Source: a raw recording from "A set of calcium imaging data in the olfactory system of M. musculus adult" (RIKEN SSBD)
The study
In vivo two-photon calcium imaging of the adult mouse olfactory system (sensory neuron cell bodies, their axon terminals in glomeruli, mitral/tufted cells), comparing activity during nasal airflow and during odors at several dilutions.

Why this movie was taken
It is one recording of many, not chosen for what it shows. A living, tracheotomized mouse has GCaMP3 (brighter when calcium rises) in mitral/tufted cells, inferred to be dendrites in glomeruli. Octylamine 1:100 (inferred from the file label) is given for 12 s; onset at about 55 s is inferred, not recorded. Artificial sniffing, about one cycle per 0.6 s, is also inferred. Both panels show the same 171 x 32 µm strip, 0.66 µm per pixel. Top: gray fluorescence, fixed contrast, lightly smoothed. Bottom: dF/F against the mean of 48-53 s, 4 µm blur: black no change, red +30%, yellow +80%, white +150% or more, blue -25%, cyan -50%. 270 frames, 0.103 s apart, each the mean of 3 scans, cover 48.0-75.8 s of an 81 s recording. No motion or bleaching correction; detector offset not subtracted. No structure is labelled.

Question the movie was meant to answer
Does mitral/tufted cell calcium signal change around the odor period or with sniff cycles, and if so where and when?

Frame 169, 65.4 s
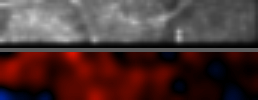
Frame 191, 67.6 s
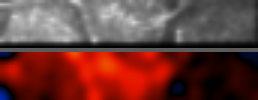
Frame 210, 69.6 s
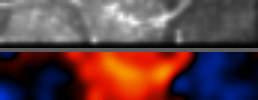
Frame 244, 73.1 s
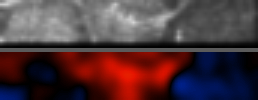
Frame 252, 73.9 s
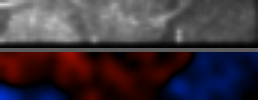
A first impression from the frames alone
A glomerulus that barely answers the odor gives its largest response, lasting seconds, around presumed odor end. Seen: the middle tuft shows a brief 20-30% rise at 55.9 s, then mostly swings of 20% or less. From about 67.6 s it climbs to about 55% (70-75% on the strand at 68.7 s) and fades in sniff-rate steps over about 6 s. The delay from the bright tuft's first response matches the 12 s exposure, and the notes report 11.8-12.4 s in all four trials. Inference: a true off-response, rebound from inhibition, relief from a high-dose block of receptors or axons, or odor falling through this receptor's best range. The last predicts an earlier response during odor at lower concentration.

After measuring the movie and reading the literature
A smell-processing patch responds most after odor ends
In four of four trials in one field of one mouse's smell centre, one patch of nerve-cell branches brightens only briefly when the odor starts, later falls out of step with its neighbour's sniff rhythm, and then gives its largest response about 12 s after odor onset, when the odor should be ending.

The cause of this response is untested: odor duration never varied, and no blank, other dilution, odor sensor or receptor-axon recording could be opened. What follows is one tuft in one field, 4 of 4 trials.

Three neighbouring dendritic tufts handle the same octylamine exposure differently. The left one answers at once, the right one rises about 2.5 s later and fades, and the middle one gives its main response when the odor should be ending. That is real. In the main trial the middle tuft brightens 22% at onset, never exceeds 29% from 58 to 66.5 s, then reaches 67%, with half-rise at 67.85 s and fall to half by 71.9 s. The rise is strongest on the U-shaped strand and stops at the tuft's borders; drift is about one displayed pixel. Half-rise comes 11.99-12.20 s after the left tuft's onset in all four trials.

The tuft does not ignore the odor. Before it, middle and left tufts oscillate together (correlation 0.66-0.79). Late in the odor they are opposed (-0.48 to -0.62), and they remain opposed through the late response until the movie stops (-0.25 to -0.72), in 4/4 trials. At an assumed 1.664 Hz the middle tuft is the one that shifts, in 41-48 of 48 blocks. At slightly different rates both tufts would have drifted, and no sniff trace exists to settle it. Filtering does not create the shift: a simulated unflipped rhythm moved by at most 11 degrees. Averaging three scans cannot reverse one tuft against its neighbour.

I favour, at about 40%, release as octylamine falls from a suppressive or saturating dose: the tuft responds briefly as odor arrives and at length as it leaves, and its altered timing continues. Against this, no clear suppression below baseline is seen, sniff modulation does not grow with the late rise, and the spatial maps mostly follow baseline brightness. Rebound from bulbar inhibition (33%) is close behind. The right neighbour is near baseline 1 s before the rise, but in two trials it was still 13-16% up at 63-64 s. Valve or pressure effects are known in lateral-bulb glomeruli, but one of three adjacent tufts responds here.

Off responses themselves are known. Homma and colleagues (PMC3578271, opened) proved them by varying odor duration and saw them in 2% of responding glomerular regions; mitral off responses and decrement-selective M/T cells are also reported. What may be new is the combination of opposed sniff timing first and a large late response that keeps it. I found no report of that in the passages read, but the likely source paper, on sniff-phase coding, could not be read and may contain it.

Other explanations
1. Bulbar rebound or release from inhibition at odor end (about 33%, inferred). For: OFF responses are known in the bulb; a network state could also hold the altered sniff timing. Against: the right tuft is near baseline 1 s before the rise (0.007-0.055), though in trials 9 and 10 it was still 0.13-0.16 at 63-64 s; little or no drop below baseline; the response lasts about 8 s. Unseen neighbours cannot be excluded.
2. Relief of conduction or depolarization block in receptor axons (about 10%). Predicts similar traces; not separable here.
3. Airflow or valve/pressure change at odor end (about 8%). Lateral-bulb receptor glomeruli do this (PMC6768483, opened). Against: one of three adjacent tufts rises, and the left tuft's rhythm does not grow.
4. Fixed 12 s latency from onset (about 8%). Formally open because duration never varied.
5. Imaging artefact (<1%): local borders, small drift and 4/4 repeats.

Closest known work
Nearest: PMC3578271 (Homma 2013; passages read). OFF responses in juxtaglomerular cells, proved with three stimulus durations (Fig 4A caption); 2% of 91 responding glomerular regions were OFF. Same: glomerular-layer calcium rise at odor end. Differs: bulk dye and no duration test here. Left as possibly new: M/T dendrites whose sniff timing departs from a neighbour's during odor and stays so through the late response.
PMC4219419 (passages read): mitral cells occasionally show off-responses. Same cell class, single cells.
PMC6397952 (passages read): a subset of M/T cells respond selectively to concentration decrements; spikes per sniff, not seconds-long dendritic calcium.
PMC6768483 (passages read): lateral-bulb glomeruli respond more after odor removal, mainly at low dose, in a region also driven by vacuum flow.
PMC7378796 (passages read): sniff-locked M/T calcium; cites Iwata 2017; only passages naming Iwata were read.
PMC7335155 and PMC5517565 (searched within): no off-response passage among the matches.

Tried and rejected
First drift script failed on a library argument, redone in a check. Per-trial sniff frequencies gave drifting phases and are not used. A common rate of 1.664 Hz came from pre-odor data and the 60-67 s window; tail-only fits gave 1.650-1.652 Hz, and absolute phases change with that choice, so the main claim now rests on the frequency-free middle-left correlation.
Processing check: a simulated unflipped rhythm added to the measured slow trace and put through the same filter gave phase differences of at most 11 deg; running-mean detrending gave the same sign change. The 3-scan averaging (0.1 s, against a 0.6 s cycle), 4 um blur and fixed contrast cannot make a local rise or reverse one tuft against its neighbour. The movie stops at 75.8 s, so return to normal timing cannot be seen. The colour panel's undeducted detector offset, and mine, make dF/F values lower bounds.
The right tuft's post-odor -8% is not claimed as suppression: pre-odor slopes are mixed in sign, but a static landmark also dims 5-8%. My earlier statement that the right tuft was nearly silent 3-4 s before the rise was too strong for trials 9 and 10 and is narrowed. Guessing a lower-dilution file failed.

